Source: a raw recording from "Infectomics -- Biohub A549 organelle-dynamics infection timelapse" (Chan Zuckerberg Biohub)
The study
Live A549 human lung adenocarcinoma cells carrying fluorescent reporters were filmed on Mantis, a correlative label-free and light-sheet microscope, to follow organelles during flavivirus infection. With this marker the archive holds 9 uninfected fields (well A2) and 45 Zika virus fields (MOI 5, five other wells).

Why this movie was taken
It is one of the uninfected control fields; no virus or vehicle was added. Left: fluorescence, green = SEC61B (endoplasmic reticulum), magenta = pAL17 (viral infection reporter). From general knowledge, not the record, such sensors are anchored in the endoplasmic reticulum and move into the nucleus once cut by the viral protease. Right: label-free phase of the same field, one plane. 57 frames, 30 min apart, from 5 to 33 h after the other wells were infected (taking the archive's time as that of the first frame). 0.260 µm per pixel. Frame 9 appears to be the one empty in the archive, shown black. Fluorescence is a projection that may not span the whole cell depth, at gamma 0.7 and fixed contrast; the brightest parts can saturate. Bleaching, drift and focus are uncorrected. Fields of one well may overlap. The recording was not chosen for what it shows and may be uneventful.

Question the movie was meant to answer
Without virus, how do the cells, the endoplasmic reticulum marker and the reporter signal look over this period, and does anything change?

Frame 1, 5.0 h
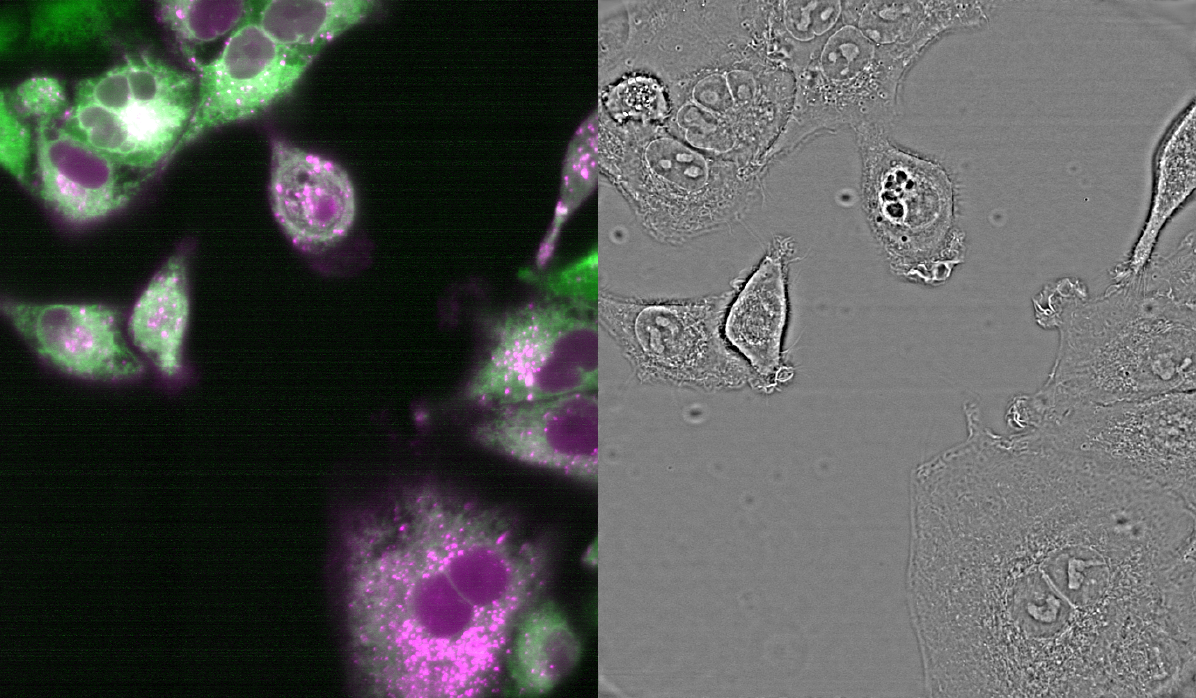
These A549 lung carcinoma cells are spread in small islands with open substrate between them, and several are extending ruffled edges into the gaps. SEC61B, a subunit of the translocon through which new proteins enter the endoplasmic reticulum (ER), marks that membrane network. It fills the cytoplasm, thins toward the flat margins, and continues into the nuclear envelope, seen as a thin line where the two nuclei of the giant spread cell press together. Those paired nuclei probably reflect failed cytokinesis, as may the several SEC61B-outlined nuclear profiles of an ER-rich cell in the upper-left island.

The infection reporter is expected to stay on the ER until viral protease frees a fragment to enter the nucleus; with a comparable sensor, uninfected U2OS cells showed no nuclear shift (PMC9640912). With no virus here, this field tests the background. That background is not zero: the giant cell and several others already carry diffuse reporter signal in their nuclei, with nucleoli intact in phase. Leaky cleavage, free fluorescent protein or high expression could explain it, so nuclear signal alone cannot mean infection. The cytoplasmic puncta, densest beside the nuclei, may be reporter collecting in lysosomes, though autofluorescence is possible.

Expression of both markers varies widely between neighbours. Most cells look adherent and healthy, but one isolated cell holds large vacuoles beside its nucleus, and a rounded, granular cell on the upper-left island may be stressed or dying.

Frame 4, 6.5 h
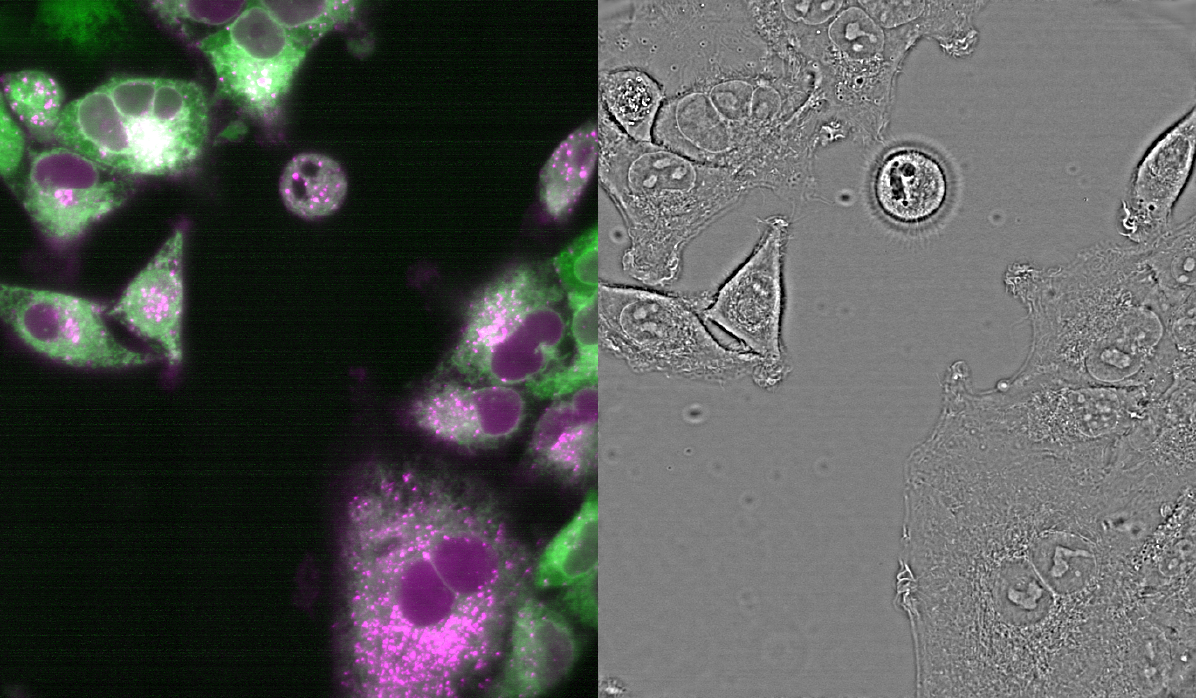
Two cells of the right-hand island divide without virus, giving a useful look at the reporter's nuclear background. One held diffuse nuclear signal at 5.0 h. By 5.5 h it had contracted, condensed chromosomes were visible in phase, and SEC61B and reporter both surrounded a dark central zone, as expected when the nuclear envelope breaks down and ER is kept out of the spindle area. By 6.0 h two daughters had nuclei, already refilled with reporter, and by 6.5 h they had moved apart. The nuclear pool is therefore probably soluble, does not coat mitotic chromosomes, and is re-imported within about 30 min. Above it, the spindle-shaped cell at the field edge became two round bodies pressed together at 5.5 h. The daughter in view has re-elongated by 6.5 h, but its nucleus is barely distinct, so the pool does not reappear equally fast in every compact cell.

The isolated vacuolated cell has withdrawn its edges and become a smooth sphere, and its reporter-filled nucleus is no longer distinct. Mitotic entry fits, but detachment or death remains possible. The granular cell on the upper-left island has changed from round to pointed, which weakens the suggestion that it is dying. Elsewhere, ruffling edges keep probing the gaps.

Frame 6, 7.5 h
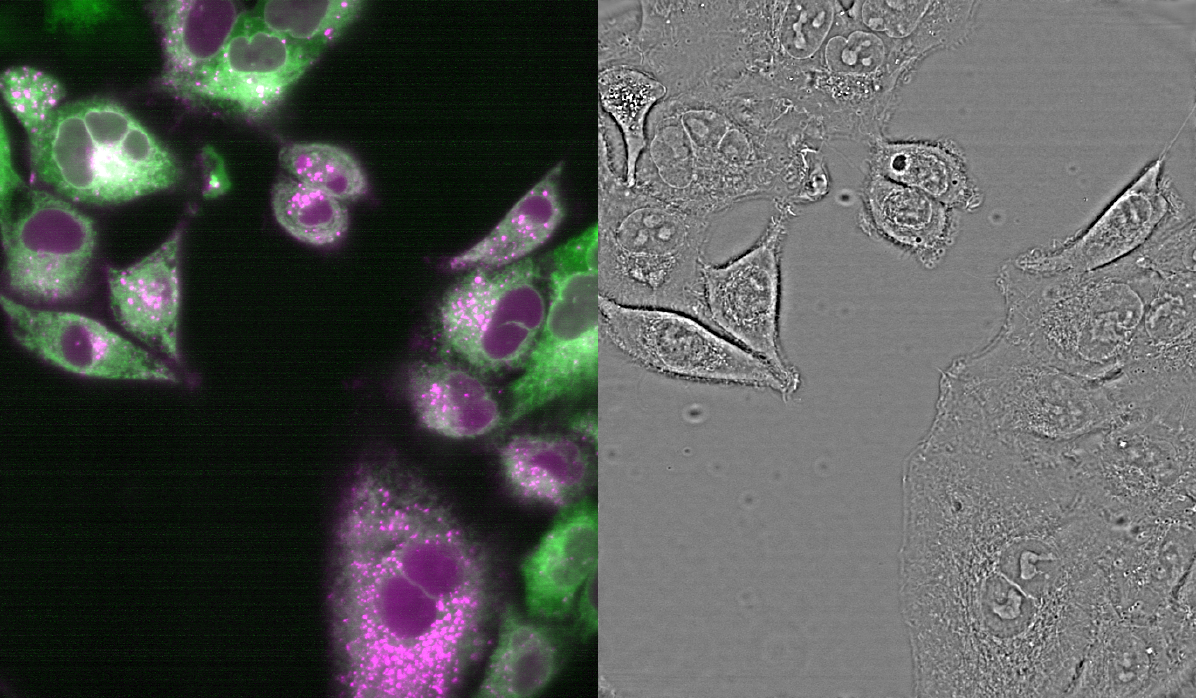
The isolated vacuolated cell was in mitosis, which settles the earlier doubt about detachment or death. By 7.0 h the sphere had become two daughters pressed together, and by 7.5 h both are re-adhering with ruffled margins. Their small nuclei already hold reporter at 7.0 h and are larger at 7.5 h, a second case of the nuclear pool returning within about 30 min of division without virus. The spindle-shaped daughter of the 5.5 h division is slower to show it: reporter is distinct in its nucleus only from 7.0 to 7.5 h, through slower import or masking by ER in a compact cell. Reporter puncta persisted through the vacuolated cell's division and now lie beside the nuclei in both daughters, as expected if they are lysosomes or other vesicles shared out at cytokinesis. The large vacuole went to the upper daughter only, so it did not prevent division.

The granular cell on the upper-left island has drawn out a long process between its neighbours, showing that it is alive and motile. Nearby, a small SEC61B-rich body without a visible nucleus has become compact and refractile, possibly a detached cell fragment. The giant cell's reporter pattern is essentially unchanged.

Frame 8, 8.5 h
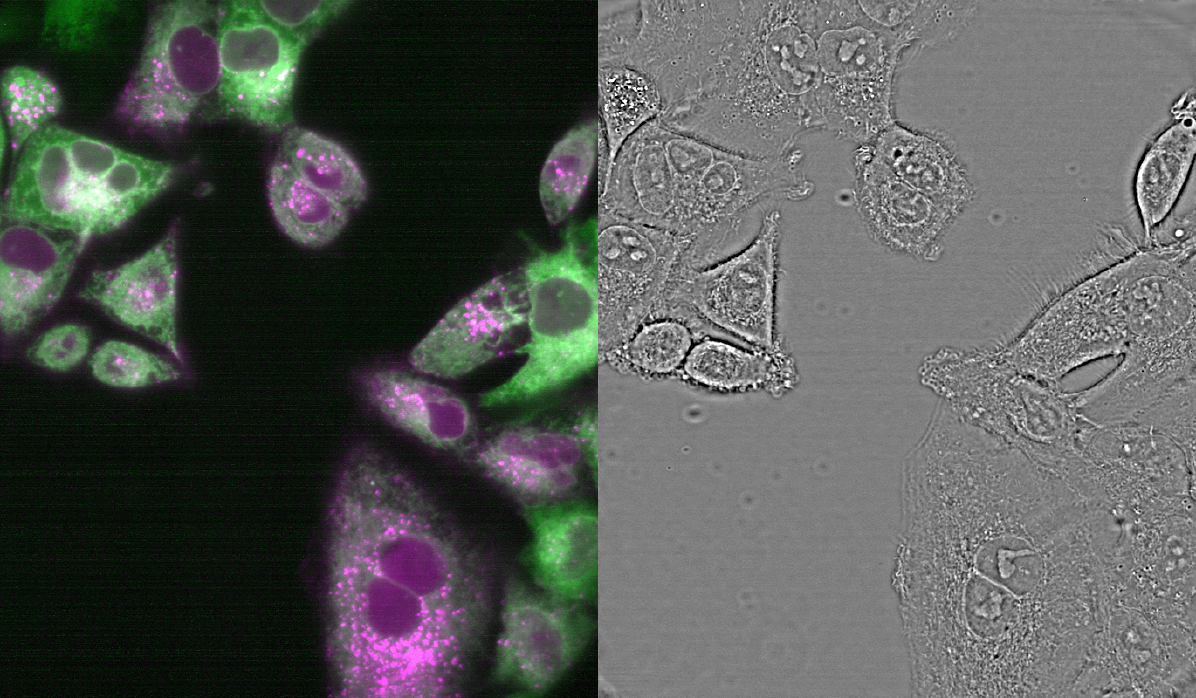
A third cell has divided in full view within the hour without virus. The spindle-shaped cell at the lower edge of the upper-left island still had a reporter-filled nucleus at 7.5 h. By 8.0 h it was a refractile oval with ER and puncta around a dark centre, and by 8.5 h it was two small daughters. Their nuclei hold only faint reporter so far, so import is probably just restarting.

In the vacuolated cell's daughters, now flatter and still adjoining, the large vacuole has shrunk to small remnants, so it was a reversible compartment.

On the right-hand island, the cell with the lobed nucleus has pulled in its margin, leaving retraction fibres, and its nuclear reporter is no longer distinct. It may be entering mitosis, but contraction could also have hidden the nucleus. Its lower neighbour, a daughter of the first division, advances a ruffled edge, while the spindle-shaped cell above is pulling away, still tethered to the island by a narrow tip.

The SEC61B-rich body has nearly vanished; lysis, uptake or resorption are all possible.

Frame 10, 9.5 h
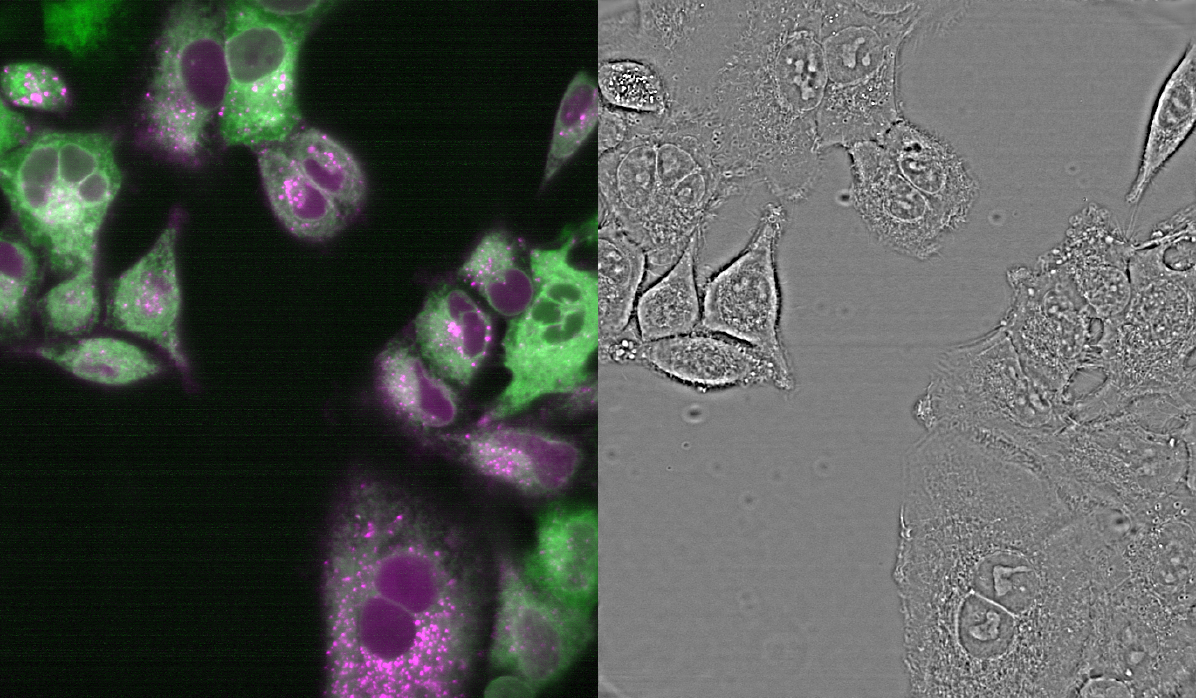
The right-hand island's contracted cell probably divided, supporting the earlier suspicion of mitotic entry. Two smaller cells now occupy its place, each with ER, puncta and a distinct reporter-filled nucleus, though the split itself was not captured. This would be a fourth division in view without virus. The lower nucleus is cleft, as the mother's was lobed. The adjoining SEC61B-rich cell, which had one smooth nucleus, now shows several dark compartments separated by SEC61B-rich strands, and in phase its nuclear outline is hard to see. Early mitosis, with ER crossing an opening nucleus, would fit; nuclear lobing or vacuoles are alternatives.

In the third division's daughters, now spreading and separating, nuclear reporter is still faint an hour later. This weakens my reading that import was just restarting: a small nuclear pool or overlying ER in these thick cells is also possible.

The cell with three nuclear profiles has withdrawn its pointed protrusion and extended toward one of those daughters. The granular cell has retracted its process into a compact oval, and the giant cell's nuclear reporter persists.

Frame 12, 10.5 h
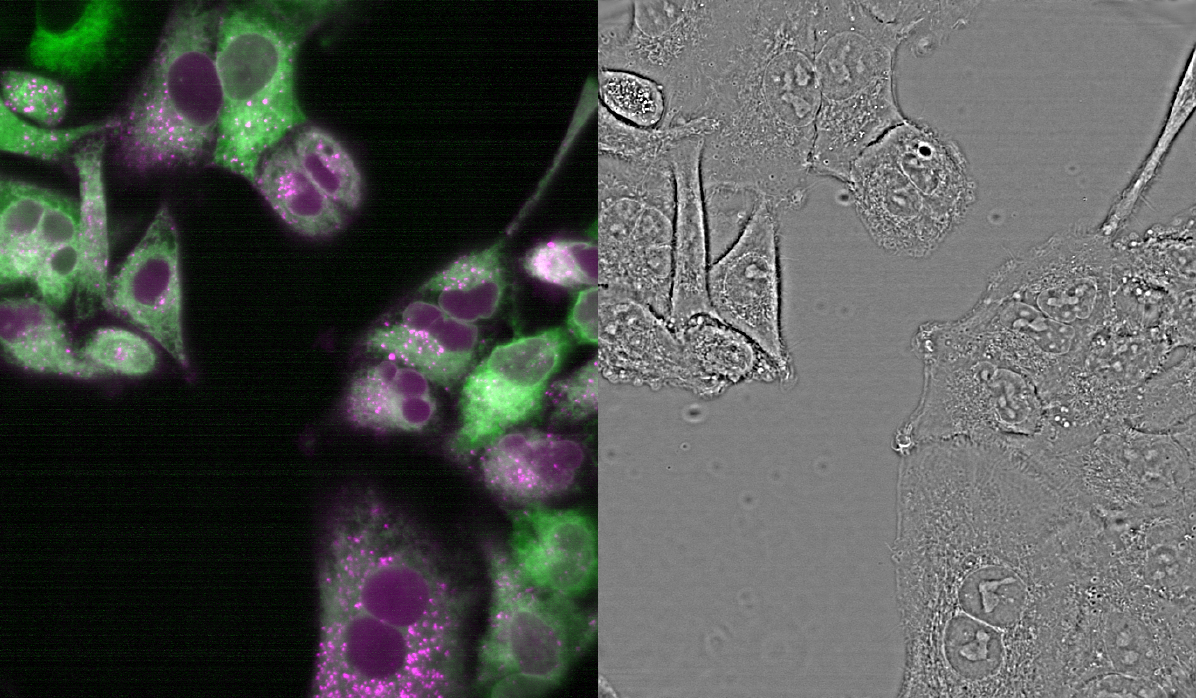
The SEC61B-rich cell on the right-hand island has probably divided, so its dark compartments were most likely ER crossing a nucleus that was opening. By 10.0 h it had shrunk into a thick, refractile body with one small nucleus, and a second SEC61B-rich body with a small nucleus lay at the field edge; by 10.5 h the nucleus in full view is larger and smooth. The split was not captured, so a neighbour entering the field remains possible. A reporter-rich cell has also moved in beside them.

In the third division's lower daughter, reporter clearly fills the nucleus at 10.0 h, about 1.5 h after the pair was first seen, and is hidden again at 10.5 h, which favours masking by overlying ER. Its sister has stretched into a narrow strip, hiding its nucleus. The triangular cell beside them, in view undivided since 5.0 h, now shows a distinct reporter-filled nucleus.

The first division's edge daughter has reshaped its nucleus into several rounded, reporter-filled profiles. The departing spindle-shaped cell has stretched a long process back to the island. In the giant cell, puncta have thinned and nuclear reporter had dimmed by about a third by 9.5 h; bleaching is uncorrected.

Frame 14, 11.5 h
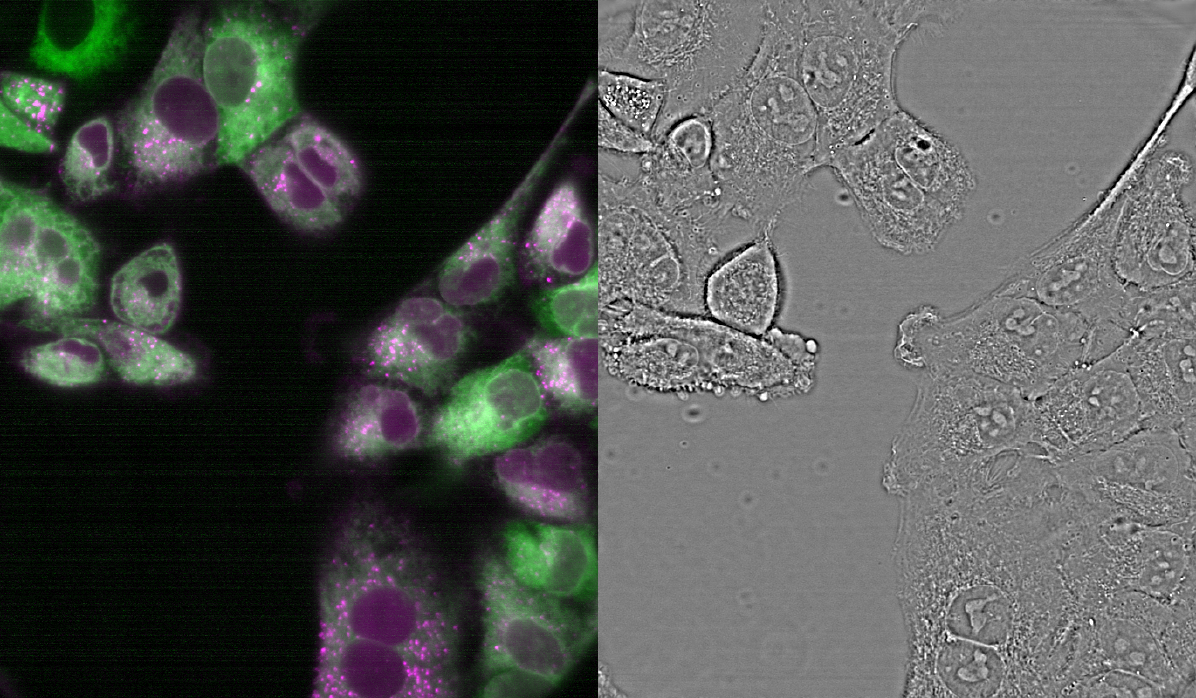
The third division's stretched sister has probably let go of one end and recoiled. By 11.0 h its long strip was gone, and a small round cell sat near the granular cell, at the strip's former upper end, with reporter clearly filling its nucleus. If this is the same cell, both daughters of that division had regained a nuclear pool within about 2.5 h, but masking in the strip hides when import was complete. The older triangular cell beside them then pulled in its corners by 11.5 h, becoming thick and refractile, with less distinct nuclear reporter. It has not divided since 5.0 h, so mitotic entry is plausible; simple contraction is the alternative. Below it, the elongated neighbours bleb at their free tip, which could mean contractile motility or stress.

On the right-hand island, the uppermost edge cell has spread along the long process, and its bean-shaped nucleus has rounded. The first division's edge daughter now shows one dense nuclear profile beside a paler lobe, so its separate-looking profiles were probably connected lobes. The giant cell's puncta keep thinning, to about half their early density around the nuclei.

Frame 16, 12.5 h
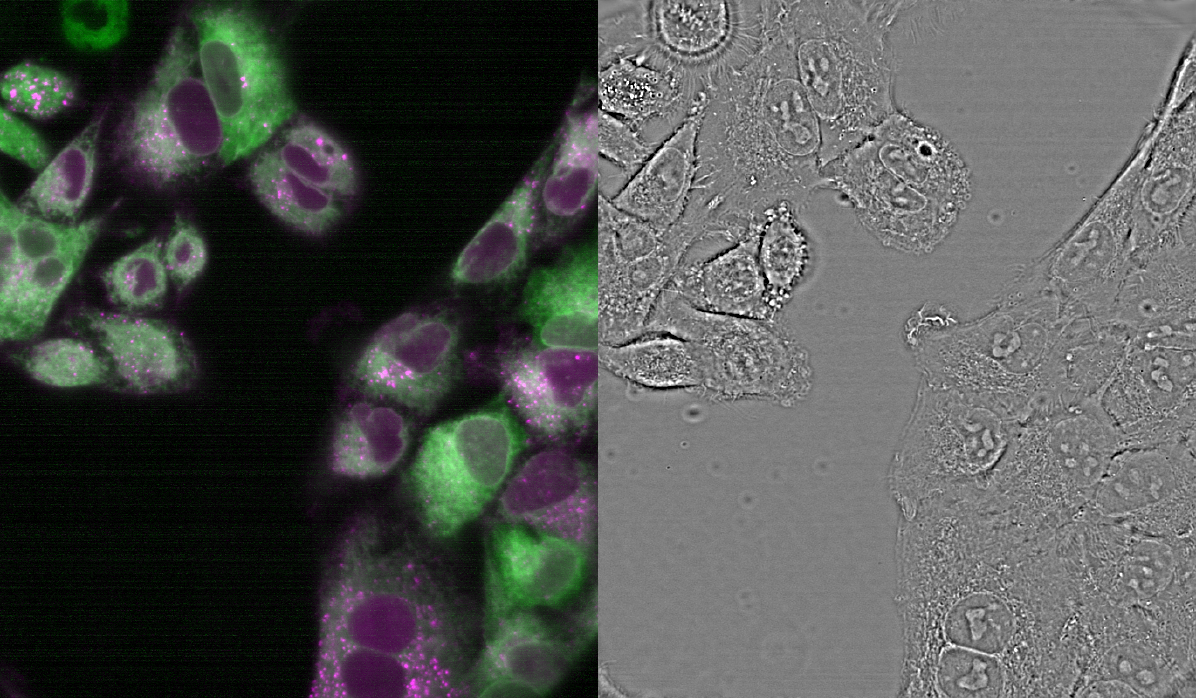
The triangular cell on the upper-left island was in mitosis, so its contraction at 11.5 h was mitotic entry. By 12.0 h two small, refractile daughters sat pressed together with blebbing edges, and by 12.5 h each has a reporter-containing nucleus. Reporter thus returns here within about 30 min of the pair being seen, as in the first two divisions, so the later appearance in the third division's daughters probably owed something to masking by ER or a small pool rather than to a generally slow import.

The blebbing neighbour below briefly rounded, then re-spread with nucleoli visible in phase, which favours reversible contraction over death. Its nuclear reporter remains indistinct, perhaps masked by ER. The small round cell has also spread, keeping its reporter-filled nucleus.

At the island's top, the SEC61B-rich cell has rounded on radiating retraction fibres, with ER around a dark centre, and is probably entering mitosis. Its reporter signal is low, so little nuclear pool is expected to leave. The giant cell keeps both nuclei, but its puncta are sparser than at the start.

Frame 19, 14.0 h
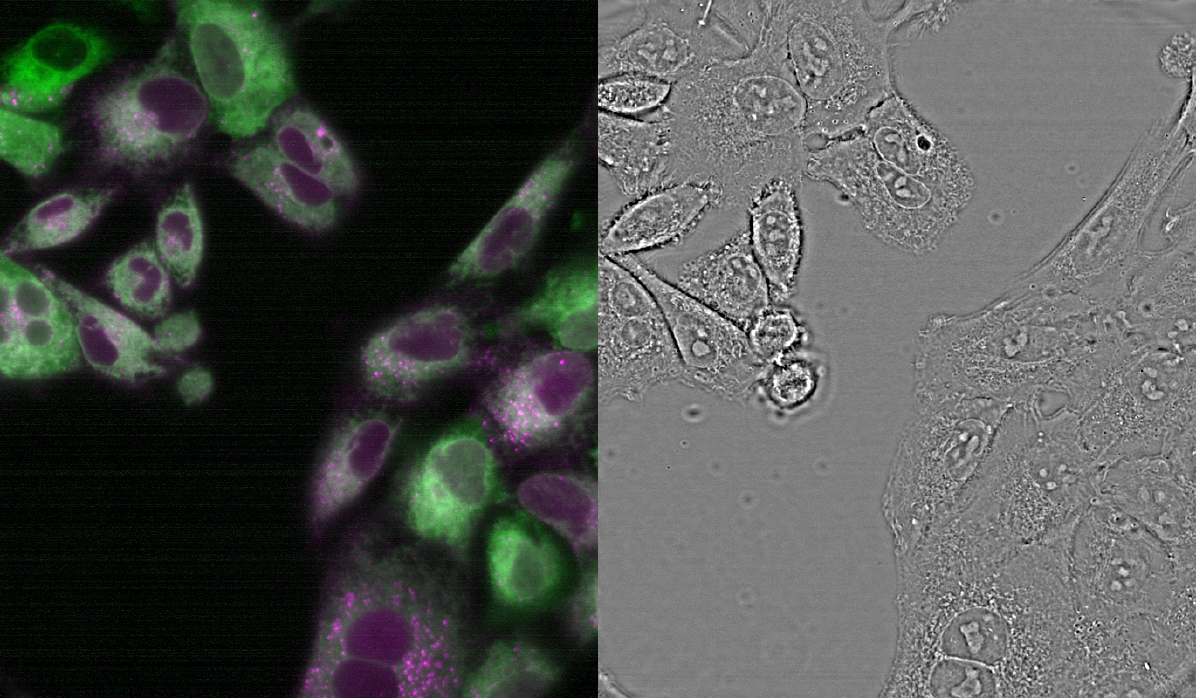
The blebbing cell at the foot of the upper-left island has probably divided, again without virus. At 13.0 h it held a distinct reporter-filled nucleus, so the pool had been masked rather than absent. By 13.5 h it had become smooth and refractile with no visible nucleus, and by 14.0 h two small, refractile bodies lie in its place. Neither yet shows a reporter-filled nucleus, so they look like very young daughters, although a cell breaking up cannot be ruled out until they re-spread. The adjoining cell has stretched out again, revealing reporter in its nucleus too.

The SEC61B-rich cell at the island's top left its rounded state quickly, being ragged at 13.0 h and flat with one reporter-poor nucleus by 13.5 h. That fits mitotic exit, but no sister is identifiable, so division remains unproven.

The triangular cell's daughters keep reporter in indented nuclei while one lengthens. On the right-hand island, the first division's edge daughter elongates along the edge. The giant cell's nuclear reporter is about half its 5.0 h level and its puncta are much sparser, although it has not divided; bleaching, clearance or falling expression could each explain this.

